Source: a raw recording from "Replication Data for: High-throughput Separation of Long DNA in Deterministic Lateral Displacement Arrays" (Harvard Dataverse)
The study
The authors drive stained, purified DNA by pressure through PDMS micropillar arrays (gaps 2.8 µm, pitch about 18 µm, row shift 1/50) and test how DNA length, concentration and flow speed affect its sideways displacement. There are no cells; motion is passive.

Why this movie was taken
It is one of a series mixing long phage lambda DNA (48.5 kbp; here 117 µg/mL) with a short-DNA ladder (0.25-10 kbp, 100 µg/mL), recorded at several lambda concentrations and pressures. This one is the outlet at 500 mbar, about 3500 µm/s in the gaps. Sample enters along one side, beside DNA-free buffer; flow is probably right to left. Two panels show the same region simultaneously, not registered: left probably lambda (YOYO-1), right probably ladder (YOYO-3), with uncorrected bleed-through. Pillars are unstained. Widefield, 10x, 1.6 µm/pixel; 50 ms exposures every 51.7 ms, from 24.27 to 35.60 s of a 60 s recording; flow start unknown. DNA passes many pillars per frame, so it is blurred and apparent pattern motion may be aliased. Contrast is fixed per panel (gamma 0.7); panel brightness is not comparable.

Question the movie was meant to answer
Where across the array do the long and short DNA leave at this concentration and speed, and how do the two distributions compare?

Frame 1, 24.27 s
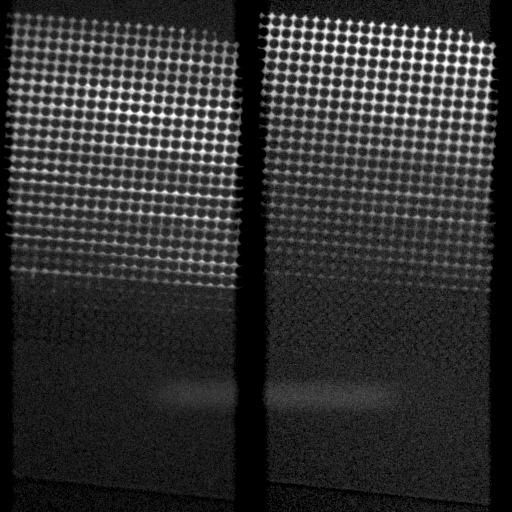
This system is a sorting device for purified DNA: passive polymers carried by pressure-driven flow through a tilted pillar lattice, whose unstained pillars appear as dark discs. At each gap, molecules that are effectively small follow their streamline and zigzag back to the average flow direction. Those above a critical size, roughly 0.6 µm by the usual empirical rule for rigid particles, are pushed off their streamline at every pillar and so stay between the same two pillar rows, which lead away from the sample side. A relaxed lambda coil should exceed that and most ladder fragments should not, but DNA is soft. At about 3500 µm/s shear should stretch lambda strongly, and 117 µg/mL is close to its overlap concentration, about 100 µg/mL in related work [PMC10893274], so neighbouring coils need not behave as separate particles. The experiment asks whether length still sets the exit position.

At the outlet, flow is already established and the two distributions differ. The presumed lambda signal is weaker beside the sample-side wall, peaks about a third of the way in and ends abruptly about four fifths of the way across the roughly 30 rows of the array, consistent with displacement. The ladder signal is strongest at that wall and fades inward, as expected for little displacement; its faint inner streaks echo lambda's and may be bleed-through. Lambda is uneven: it is concentrated in narrow streaks along certain lanes, and a few outer lanes are richer upstream, so its transport may be collective or unsteady. One frame cannot decide.

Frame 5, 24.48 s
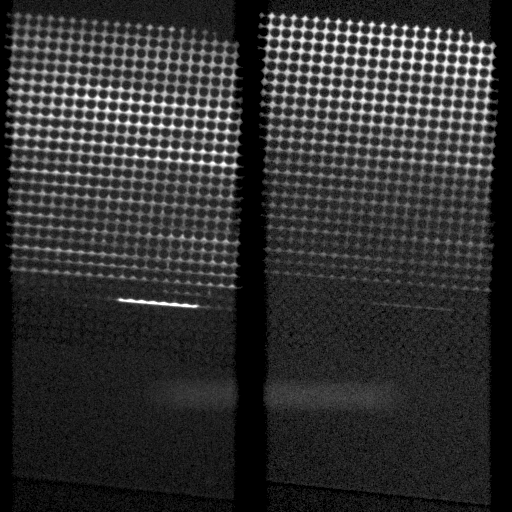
A compact, DNA-rich object has just crossed the outlet in bumped mode. It enters upstream at 24.43 s, and by 24.48 s its blurred track begins where the last one ended, confirming the inferred flow direction. Each full exposure carries it past about seven pillars, roughly 130 µm or 2.6 mm/s, plausible for an average over gaps and wider pores. It holds one lane parallel to the rows, two rows beyond the lambda front, so it is probably above the critical size: perhaps a lambda aggregate or tangle, though a stained contaminant is possible. Its ladder counterpart is only about 7% as strong and is probably bleed-through.

At that speed the field empties in about 0.15 s; streaks in the dense core move more slowly, four to five pillars per exposure, so the core is replaced in about 0.2 s. Yet lambda's outer limit stays put while individual lanes brighten and fade. The exit range is therefore steady here, but delivery is patchy. By the end lambda's outer lanes have dimmed upstream, leaving a sharp step beside the bright central band. The ladder shows a weaker step, but in its panel lambda's streaks echo several times more strongly, relative to lambda, than the compact object does. If that object is YOYO-1-stained lambda, bleed-through alone is too small, and short DNA sharing the disturbed flow, or dye exchange, may contribute. The ladder's main distribution still hugs the sample-side wall.

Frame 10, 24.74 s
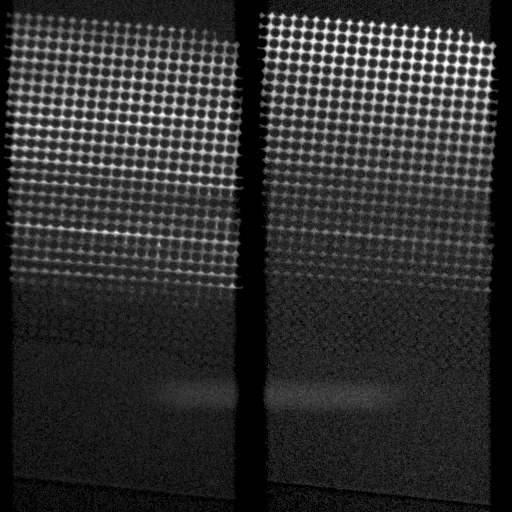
The lambda stream is rearranging its internal lanes while keeping the same exit limit. The compact object leaves downstream by 24.58 s. The sharp inner step between dense and sparse lambda then lies about two rows farther from the sample-side wall than before, and the central band is less peaked. The DNA in view has been replaced at least once in this time, and bumping only carries molecules along their row. The shift therefore probably reflects material already redistributed upstream, rather than coils crossing lanes here.

One outer lane brightens upstream at 24.68 s and is bright mostly downstream by 24.74 s, as expected if a DNA-rich packet is being swept through at roughly the speed of the flow. This supports patchy delivery, perhaps from fluctuating concentration or entangled lambda moving collectively.

The ladder panel repeats both the shifted step and the streak faintly, so bleed-through and a shared flow disturbance remain inseparable. Its main distribution stays against the sample-side wall.

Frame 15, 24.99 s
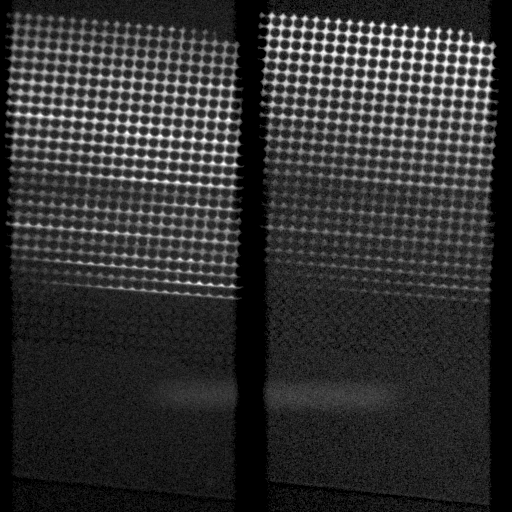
The lambda stream delivers a new DNA-rich parcel whose outer edge lies about one row farther from the sample-side wall. A previously faint lane just outside the front brightens upstream at 24.89 s, and its leading end reaches mid-field by 24.94 s and most of the way across by 24.99 s. That is roughly 130-150 µm per exposure, matching the compact object, so here the motion is probably genuine advection rather than aliasing. Downstream, sparser DNA still occupies the outermost lanes. My earlier claim of a steady outer limit therefore held only briefly.

A bright streak in the central band also passes downstream, entering at 24.79 s and staying on its row. Both events suggest that lateral rearrangement happens upstream and is carried in. Shear probably stretches overlapping lambda coils faster than they relax, so elastic stresses could make the stream unsteady, though uneven feed remains possible.

The ladder shows only a faint echo of the new lane, while its main distribution remains against the sample-side wall.

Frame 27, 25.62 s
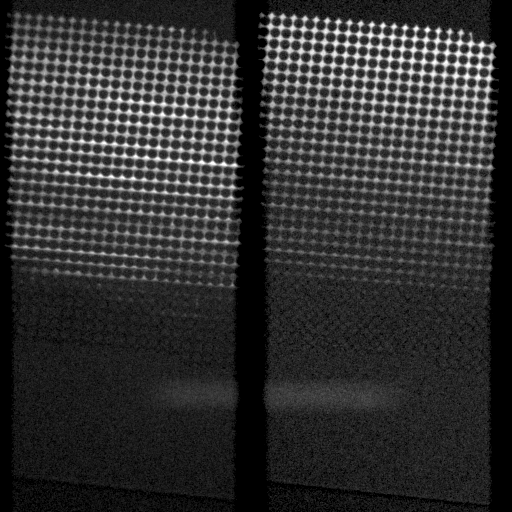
The lambda stream pulls its dense outer edge back by one to two rows, so the wider parcel at 24.99 s was a transient excursion. By 25.10 s its outermost lane has dimmed, and at 25.20 s only sparse DNA remains there. At 25.30 s another DNA-rich parcel enters two rows farther in, and by 25.41 s it fills that lane as a bright outer border, with thinner DNA beyond it and again without visibly crossing rows. A few faint flecks outside the front at 25.51-25.62 s are probably isolated molecules or small tangles.

The dense central band also loses its sharp inner step: its DNA now grades into the sparser outer lanes, with a couple of lanes brightened upstream. With three to four field volumes passing in this interval, each pattern is new material. The mean exit range is thus stable to one or two rows while its internal structure fluctuates, which fits collective, unsteady transport upstream but does not exclude uneven feed.

The ladder's step softens too, still ambiguous between bleed-through and shared flow; its peak stays at the sample-side wall.

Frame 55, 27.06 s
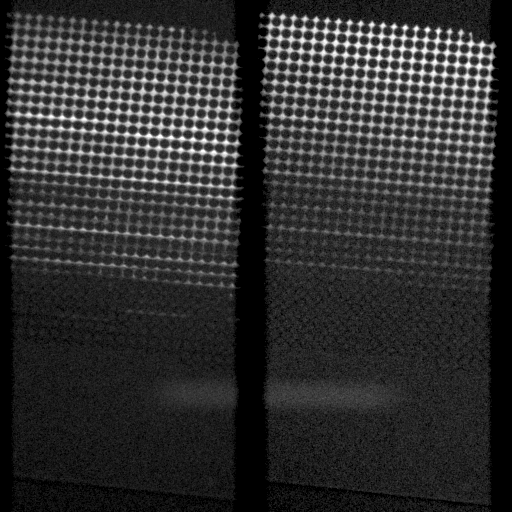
The lambda stream alternates between two internal arrangements while its outer exit limit stays within about a row. From 25.87 to 26.60 s one enriched lane marks the edge almost continuously, although DNA crosses the field several times; by 26.86 s that lane has thinned and the one inside it has taken over. At 25.62 s the dense central band graded outward. By 26.60 s and again at 27.06 s it ends in a sharper step, beyond which sparser DNA fills the outer lanes, concentrated in a few narrow streaks. A lane four rows inside the edge is also enriched at 25.87, 26.34 and 27.06 s. Fresh DNA thus repeatedly enters the same lanes, perhaps through a recurring instability upstream or uneven feed.

A few rows beyond the front, compact objects appear as short tracks at 26.60 and 27.06 s, parallel to the rows. The longer track spans about five or six pillars, so these probably move in bumped mode. Their recurrence makes occasional lambda tangles or aggregates more plausible than one stray contaminant, without proving it.

The ladder still peaks at the sample-side wall and again faintly echoes lambda's step, so sorting by length persists, with substantial overlap.

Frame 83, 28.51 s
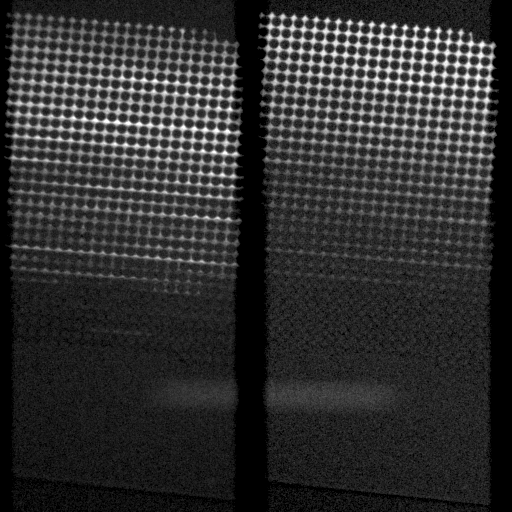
The lambda stream goes through another thinning and refilling of its outer lanes. By 27.32 s the enriched outer lanes have thinned, the dense core grades into sparse DNA, and by about 27.4-27.5 s the dense edge has pulled back some two rows. At 28.05 s two narrow, DNA-rich lanes again mark the front, but by 28.51 s one dominates, a couple of rows farther in. A lane about two rows beyond the step seen at 27.06 s is bright at 27.79, 28.05 and 28.51 s, so enrichment recurs but not in one fixed lane.

At 27.32 and 28.51 s, a patch at the front also contains DNA between successive pillars of a row, linking adjacent lanes. Such segments tend to stay in the same gap into the next exposure while lane DNA moves on by about six pillars. This is probably lambda caught around pillars or in slow pockets between them; vortices form between pillars in other arrays of concentrated lambda [PMC10603618]. Some exchange between lanes may therefore occur here, not only upstream.

Compact objects still pass beyond the front in varying rows. One crosses at 27.22-27.58 s at only two to three pillars per exposure, well below the fastest objects, so it is probably a tangle slowed by pillars or riding in slower fluid. The ladder remains concentrated at the sample-side wall, so the average separation survives these fluctuations.

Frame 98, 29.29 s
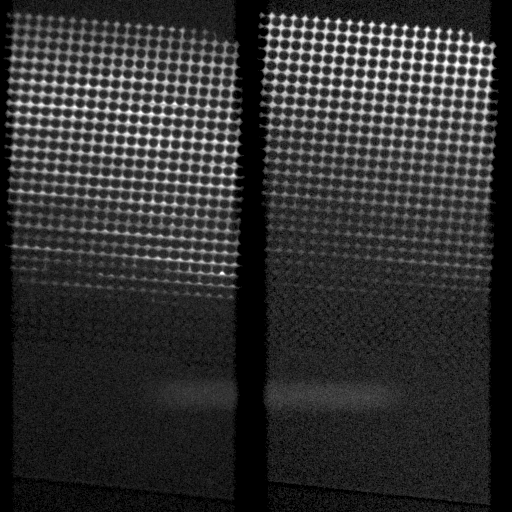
The lambda stream receives DNA-rich parcels that span several lanes at once, so its fluctuations look at least partly collective. At 28.93 s several outer lanes are enriched only upstream, their leading ends at different distances along the array. By 29.03 s enriched lanes cross most of the field. By 29.29 s another parcel fills the sparse zone upstream, while the downstream part still holds thinner DNA, making an oblique boundary across many rows. The dense core has also flattened, its strongest streaks fading. Concentration waves are known from lambda flowing in pillar arrays at about 400 µg/mL [PMC10893274]; elastic stress in crowded, stretched coils is a plausible cause here, though uneven feed could also contribute.

DNA again links neighbouring lanes near the front at 28.62 s. From 28.72 to about 28.97 s a compact spot just beyond the front keeps its row and advances only one or two pillars per exposure at first, then faster, probably a tangle dragging on pillars. At 29.29 s another intense spot sits upstream without a long track: probably a tangle briefly held at a pillar, or one that entered late in the exposure.

The outer limit stays within about a row, and the ladder still peaks at the sample-side wall, faintly echoing the parcel.

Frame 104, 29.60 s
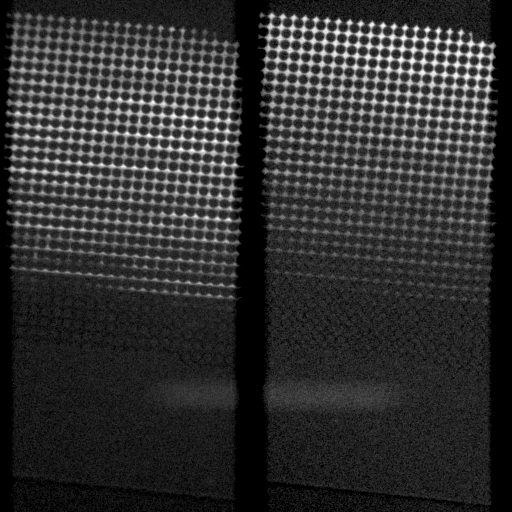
A DNA-rich object is briefly held against the pillars while lambda streams past it. The intense spot at the front sits near the same pillar at 29.34 and 29.39 s, having moved only about one pillar since 29.29 s, and is gone by 29.44 s. That rules out my suggestion that it merely entered late in the exposure. It is probably a lambda tangle that snagged and was then released or pulled apart. A second compact object crosses beyond the front from 29.39 to 29.50 s at about seven pillars per exposure, so similar objects can also pass freely in bumped mode.

The lambda parcel fills the sparse outer lanes across the field by 29.44 s, erasing the oblique boundary, and the lanes thin again downstream by 29.60 s. From 29.50 s a further outer lane fills from upstream. Its leading end seems to advance only three or four pillars per exposure; that could be a concentration wave slower than the DNA, but the front is gradual, so its speed is uncertain. The ladder's distribution stays at the sample-side wall.

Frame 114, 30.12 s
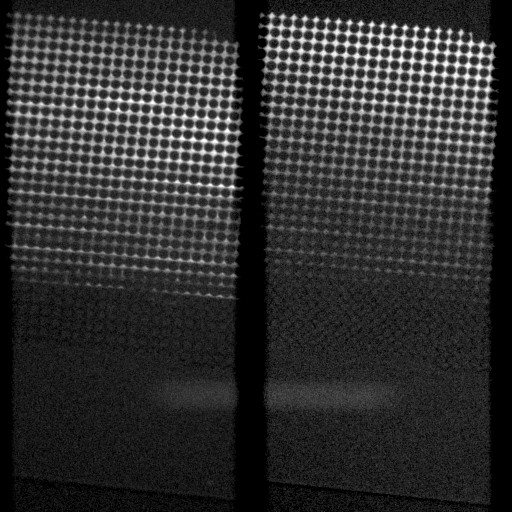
The lambda stream goes through another cycle of outer-lane filling, draining and refilling, and its enriched segments now look carried by the flow. Bright stretches of DNA keep to their row while advancing about five or six pillars per exposure (29.70-29.75 and 29.96-30.01 s), close to the compact objects' seven. The outermost lane, half filled at 29.60 s, is occupied across most of the field by 29.70 s, which requires at least four pillars per exposure and weakens the slow concentration wave I suggested.

By 29.86 s the dense core ends in a sharp step, with sparse DNA and two narrow streaks beyond it. Some DNA links neighbouring lanes there, so local exchange remains possible. By 30.12 s the outer core is thinner downstream, while a denser parcel with a sharp edge enters upstream; the outermost lane is interrupted mid-field. Collective instability upstream remains likely, but uneven feed could do the same.

Compact objects again pass beyond the front, probably lambda tangles. The ladder still peaks at the sample-side wall, with faint echoes of lambda's streaks.

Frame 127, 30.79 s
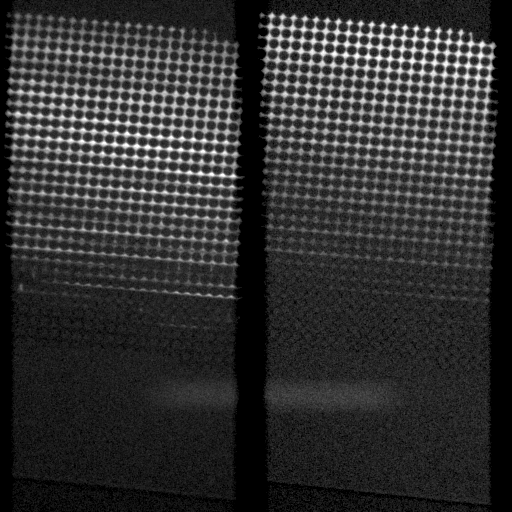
The lambda stream passes through a blurred state, then sorts back into narrow lanes. The outermost lane's last dense segment is carried downstream by 30.22 s, and by 30.32 s the front has thinned. At 30.48 s the sharp streaks there are largely gone: lambda grades smoothly outward and also lies between the lanes, in the gaps between successive pillars. Some coils have probably mixed across rows, here or upstream, blurring the focusing that bumping produces.

An uneven, denser parcel follows at 30.58 s. A faint compact object two rows beyond the usual edge creeps along its row from about 30.37 to 30.63 s at only one or two pillars per exposure, while other short tracks appear beyond the front at 30.58 and 30.69 s, so tangles or aggregates may arrive in clusters and at different speeds. By 30.79 s lambda is again concentrated in narrow outer lanes separated by DNA-poor spaces. The outermost is bright upstream, in the same row as at 30.12 s, and fades downstream. About four field volumes have passed, so fresh DNA is reusing a recurrent exit limit; collective instability or uneven feed could drive the cycle.

The ladder stays strongest at the sample-side wall, faintly echoing the new streaks.

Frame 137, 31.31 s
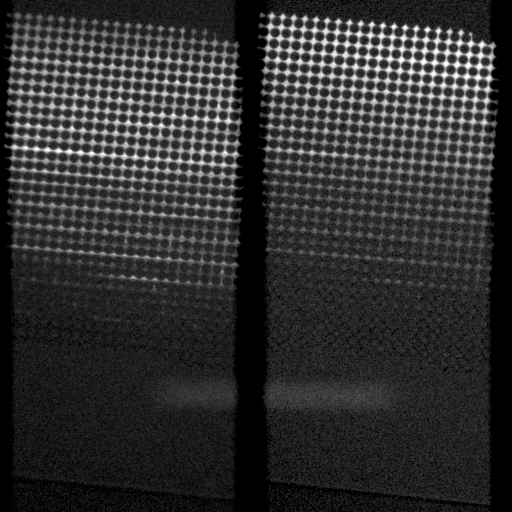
The lambda stream empties its outermost lane and starts refilling one row closer to the sample-side wall, so its exit limit again wanders by a row. The enriched lane spans the field by 30.89 s. Its trailing end then enters upstream, moving about seven pillars from 31.15 to 31.20 s, and the lane is empty by 31.31 s. That pace matches the compact objects, which favours a DNA-rich segment being swept out over a slower concentration wave. By 31.31 s DNA enriches the neighbouring inner lane, only in the upstream half, while a lane farther in stays occupied throughout.

The dense core meanwhile sharpens to a step, its border streak brightest upstream at 31.15-31.20 s and downstream at 31.31 s. DNA links adjacent rows near the front at 31.05 and 31.31 s, probably entangled or briefly pillar-held lambda allowing limited exchange. A track beyond the front at 31.31 s covers only about three pillars, so that object may have been slowed.

The ladder keeps its wall-side peak and repeats both changes at roughly 40% of lambda's amplitude, against about 7% for the compact object at 24.48 s. Unless that object carried unusually little of the ladder's dye, bleed-through cannot explain the whole echo; co-travelling ladder DNA or dye exchange are alternatives.

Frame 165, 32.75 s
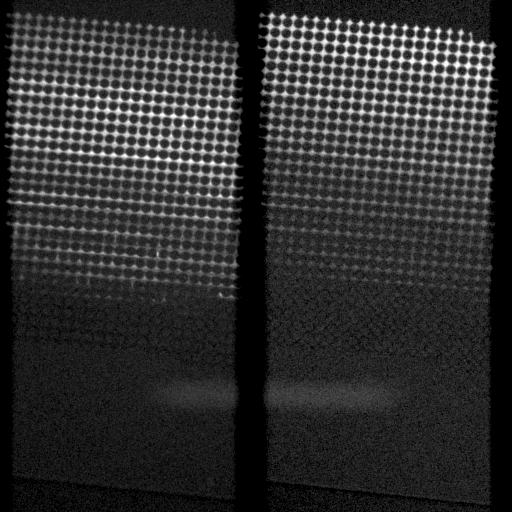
The lambda stream completes another outward-and-back swing, and DNA now seems to wrap around pillars at its edge. At 31.56 s the dense core ends in a sharp step; by 31.77 s it grades outward, and by 32.29 s a lane about a row beyond the partly filled one at 31.31 s is enriched across the field. By 32.50 s that lane has thinned, most clearly downstream, and the sharp step is back, with the core densest upstream. Several field volumes have passed, so fresh lambda again enters similar arrangements. Core border and edge change in the same period but not in step, so they give no clear evidence for one collective motion, and uneven feed remains possible.

At 32.75 s short hooked or U-shaped segments curve around pillars at the front, and a compact spot sits among the outer lanes. DNA lies between successive pillars unusually often from about 32.5 s. A stretched lambda is only about as long as one pillar spacing, so the larger hooks are probably several entangled molecules, or tangles draped around a pillar; pockets of slow, recirculating fluid between pillars could hold them too. Any of these would help DNA move between lanes.

The ladder keeps its wall-side peak, so average sorting persists.

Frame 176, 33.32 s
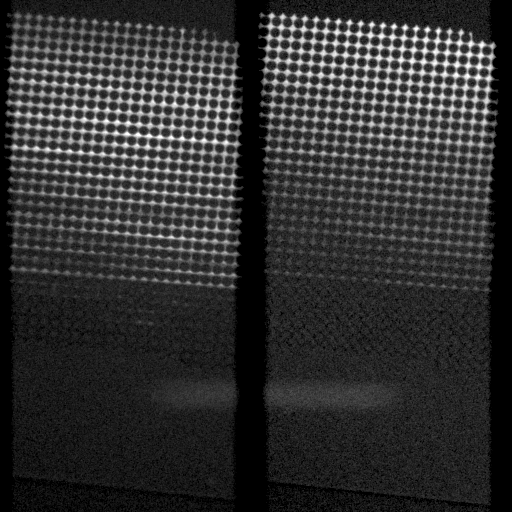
The lambda stream gathers its outer edge into one well-defined lane while the core behind it loses its sharp border. DNA enters a lane just beyond the front only sparsely, upstream, at 32.86-32.96 s, and this has gone by 33.12 s. The next lane inward then becomes the outer limit and stays enriched across the field to 33.32 s. Roughly one field volume passes in that time, so successive material shares the same exit limit. Meanwhile the core, still sharply stepped at 33.12 s, grades outward by 33.32 s, with its outer lanes denser upstream. The core border can therefore dissolve while the edge lane stays where it is.

Hooked segments recur beyond the front at 33.06-33.12 s, supporting tangles rounding pillars. By 33.32 s two short row-parallel tracks lie several rows farther out. They span only one or two pillars, so these objects are probably slowed by pillar contact, unless they are fragments only partly captured in the exposure. The ladder keeps its wall-side peak and faintly repeats lambda's edge lane, more strongly than the compact object's weak echo would predict from bleed-through alone.

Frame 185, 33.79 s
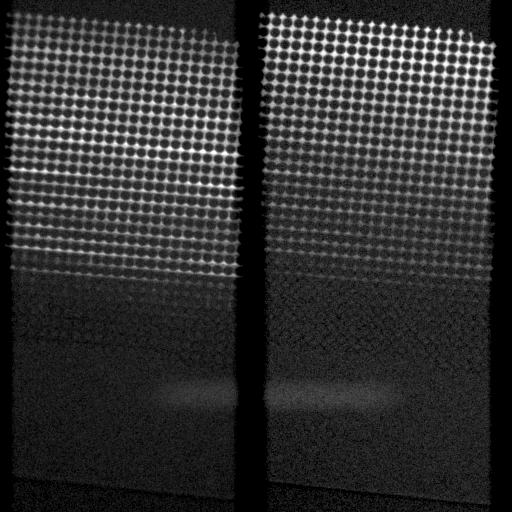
The lambda stream rebuilds its dense core border and splits its edge into two enriched lanes, then pulls back slightly. At 33.38 s the core still grades outward; by 33.58 s a sharp step has returned, with two DNA-rich lanes at the front separated by a poorer one. By 33.79 s the outermost has faded, while the poorer lane has filled upstream. Two to four field volumes have passed, so this is fresh lambda arriving already redistributed. DNA also links outer rows at 33.58-33.69 s, and sparse DNA lies a few rows beyond the front upstream at 33.79 s, so some lambda escapes lane focusing.

One compact object beyond the front appears trackable from 33.32 to 33.69 s, keeping to its row and advancing only one or two pillars per exposure before nearly stopping. This favours my slowed-object reading of the short tracks over partial capture: probably a tangle repeatedly snagging on pillars while still being bumped, although separate look-alike objects remain possible.

The ladder keeps its wall-side peak, faintly echoing lambda's step and streaks.

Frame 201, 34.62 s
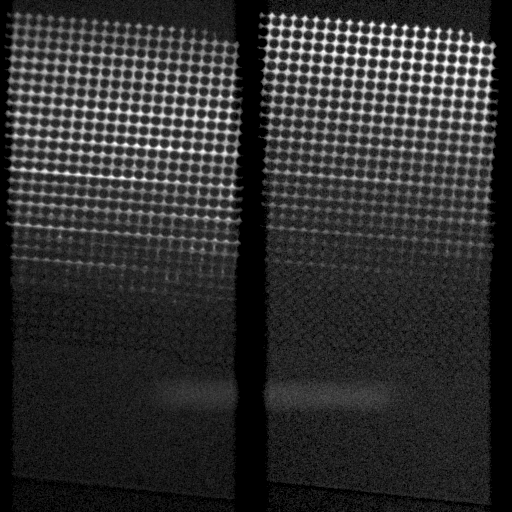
The lambda stream takes in a dense parcel, then thins its outer lanes until their focusing partly breaks down. At 33.94-34.05 s a sharp core step overlooks a sparse zone crossed by narrow enriched lanes. By 34.20 s a parcel enriches several core and outer rows upstream, with an oblique boundary like that at 29.29 s, and by 34.36 s the core grades outward. The outer zone then drains, and by 34.62 s the step is back. Its border streak lies in about the same lane as at 33.79 and 34.05 s, although several field volumes have passed, so this core limit is more reproducible than the outer lanes.

At 34.62 s the outermost lane survives only downstream. Upstream, lambda instead lies between successive pillars, linking several rows, with hooked segments among them. One pair of bright segments flanking a single pillar is in the same place at 34.56 and 34.62 s while the lane beside it has emptied by several pillars, so this DNA is held rather than flowing with the lane. Tangles or stretched, entangled coils draped on pillars, or slow pockets between them, probably spread DNA across lanes there, although mixing could have begun before the field of view; uneven feed could explain the thinning but less readily the links.

The ladder keeps its wall-side peak, with faint echoes of the streaks and links, so average sorting persists.

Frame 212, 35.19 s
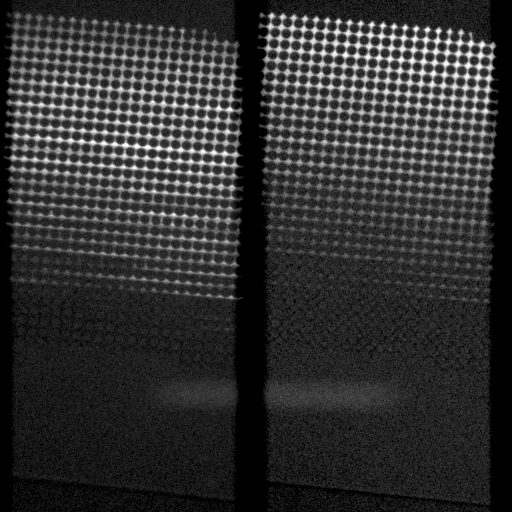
The lambda stream re-establishes lane focusing and sends its enriched edge about two rows farther from the sample-side wall. The linked, disordered patch lies mostly downstream by 34.72 s and has largely gone by 34.93 s. Individual linking segments keep to their gaps for about an exposure or two before fading, so the disturbance probably moves downstream as pillars catch and release DNA in turn, without any lasting anchor. Meanwhile a denser parcel enters upstream across several lanes. New outer lanes start upstream at 34.82 and 34.93 s, and the outermost persists to 35.19 s, brightest upstream, in a row that sparse DNA had already reached upstream at 34.62 s.

The core's sharp border has dissolved into a gradual decline, so the border I called reproducible is also temporary. Three to four field volumes have passed, so the new pattern was probably set upstream by collective instability or uneven feed. A few faint tracks beyond the front suggest further tangles.

The ladder keeps its wall-side peak and faintly repeats the new outer lane, too strongly for bleed-through alone if the compact object at 24.48 s is a fair guide.

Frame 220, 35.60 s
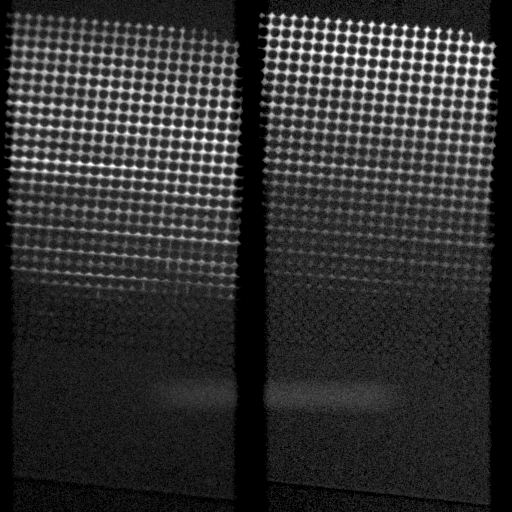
The lambda stream rebuilds a sharp core border, then loses material from its outermost lane, so the dense edge retreats about one row. The enriched outer lane spreads downstream by 35.39 s. The core border brightens upstream at 35.39-35.44 s and downstream by 35.55-35.60 s, consistent with an enriched segment being carried through. By 35.60 s the outermost lane is sparse upstream, where DNA also links several rows, so lane focusing is again partly breaking down.

About three rows beyond the front, one compact object seems to keep its lane from 35.19 to 35.60 s, advancing about two pillars per exposure, roughly 0.6 mm/s, without stopping. It is probably a bumped tangle slowed by repeated pillar contact, though it could also be travelling in the slower fluid near the channel floor or ceiling.

The ladder still peaks at the sample-side wall, faintly echoing lambda. On average, then, lambda leaves farther across, but the distributions overlap and lambda's is broad and unsteady. Collective elastic flow upstream probably contributes, but uneven feed remains possible.

